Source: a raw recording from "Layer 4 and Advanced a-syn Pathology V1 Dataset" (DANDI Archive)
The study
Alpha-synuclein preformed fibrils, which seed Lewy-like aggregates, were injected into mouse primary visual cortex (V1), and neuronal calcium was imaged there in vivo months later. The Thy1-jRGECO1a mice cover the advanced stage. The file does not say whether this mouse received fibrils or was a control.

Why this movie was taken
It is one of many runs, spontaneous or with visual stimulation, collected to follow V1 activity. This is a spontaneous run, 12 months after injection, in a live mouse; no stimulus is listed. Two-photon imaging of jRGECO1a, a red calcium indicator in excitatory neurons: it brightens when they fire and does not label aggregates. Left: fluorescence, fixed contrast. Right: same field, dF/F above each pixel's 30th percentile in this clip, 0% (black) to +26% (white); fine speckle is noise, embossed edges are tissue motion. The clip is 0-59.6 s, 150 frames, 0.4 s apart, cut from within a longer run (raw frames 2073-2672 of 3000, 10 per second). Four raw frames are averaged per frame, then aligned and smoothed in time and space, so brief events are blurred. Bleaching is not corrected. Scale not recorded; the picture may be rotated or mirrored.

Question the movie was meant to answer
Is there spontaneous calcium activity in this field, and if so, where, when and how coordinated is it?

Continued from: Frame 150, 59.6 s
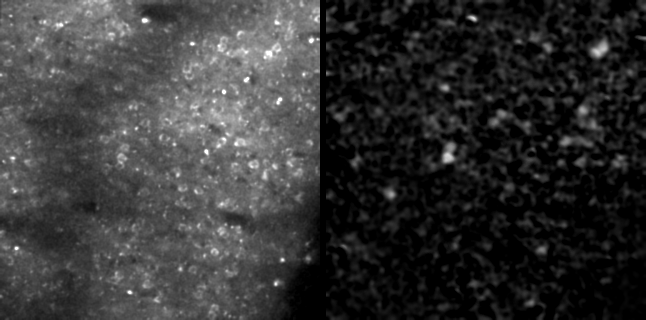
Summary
Excitatory neurons in V1 fire when recurrent, thalamic and state-related inputs drive them. Calcium enters with the spikes, brightens jRGECO1a, and is then cleared, mostly within a second or two here. For most of the minute, activity passed among small, changing sets of scattered neurons, many of them re-recruited. Three overlapping cells opened the clip at 0.4-1.2 s, and two of them fired together again at 45.2-46.4 s. Three cells in a column brightened together at 8.0 s, and part of the 14.0 s group returned at 16.4 s. Two population bouts broke this pattern. At 38.4-39.6 s about 28 of 121 active sites fired together, turning over from left and lower-edge cells to central and right-hand ones as the diffuse signal rose. At 47.2-48.4 s the network repeated it: 20 of 22 sites were the same, in much the same order. Four early members fired again at 53.2-54.0 s without the later ones. The clip ended with a small upper-field group at 59.6 s. Field-wide dimming followed both bouts (40.4 and 49.2 s). Tissue movement contributed to the first; in the second the solid spots held steady, so neuropil signal itself probably fell.

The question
Yes. Spontaneous activity is clear: compact somatic signals rise and decay throughout, for example at 0.0-2.0, 8.8-10.4, 41.6-42.8 and 53.2-56.0 s. It occurs across the field, without a fixed focus or continuous travelling front. Coordination is mostly loose: overlaps such as 23.6 and 35.6 s (10-14 sites) are no more than independent firing would give. Both bouts exceed chance, since shuffling each cell's activity in time gave at most 16 co-active sites in 95% of trials, against 28 and 20 here. Even then most active sites stay silent, so these are ensemble events, not whole-population bursts. Their source (recurrent circuits, arousal, movement or an unlisted stimulus) cannot be told from one clip. Above-chance co-activation also appears in another run from this mouse and one from a second mouse. The movie cannot show an effect of synuclein: treatment is unknown for these animals.

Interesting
1. A set of neurons fired twice in the same order, 8.8 s apart. Whole somata brightened beside solid spots that stayed fixed, so a repeated focus shift is unlikely. An ensemble wired by recurrent connections, or one input delivered twice, could do this. The repeat is secure, its cause is not. In mice with seeded synuclein in somatosensory cortex, other work found higher spontaneous activity and stronger correlation during whisking [PMC8643497], so movement matters. Test: search the full run for the sequence, with running, pupil and screen records, then stimulate the early cells holographically and ask whether the late ones follow.

2. The diffuse signal swings by 5-8% and only partly follows somatic firing; the two move oppositely near 14.0 and 23.6 s. Small solid spots do not dim in the main rises and keep their brightness in the 49.2 s trough, which favours neuropil calcium, perhaps carrying long-range input, over refocusing. Confidence is moderate, and low for 40.0-40.4 and 56.8 s, when movement is evident. Test: a calcium-insensitive second-colour reference and axon-targeted imaging.

3. Some cells are favoured outside the bouts too. One lower-half neuron fired at 1.2, 6.8, 10.8, 13-14, 16.4 and 45-46.4 s. It may be more excitable or receive stronger input. Neighbours show no special link: activity correlates weakly within about one soma width, where blur contributes, and hardly at any greater distance. Recurrence is secure, its cause is a guess. Test: rank cells by event rate across runs and days, then measure their excitability by patch clamp.

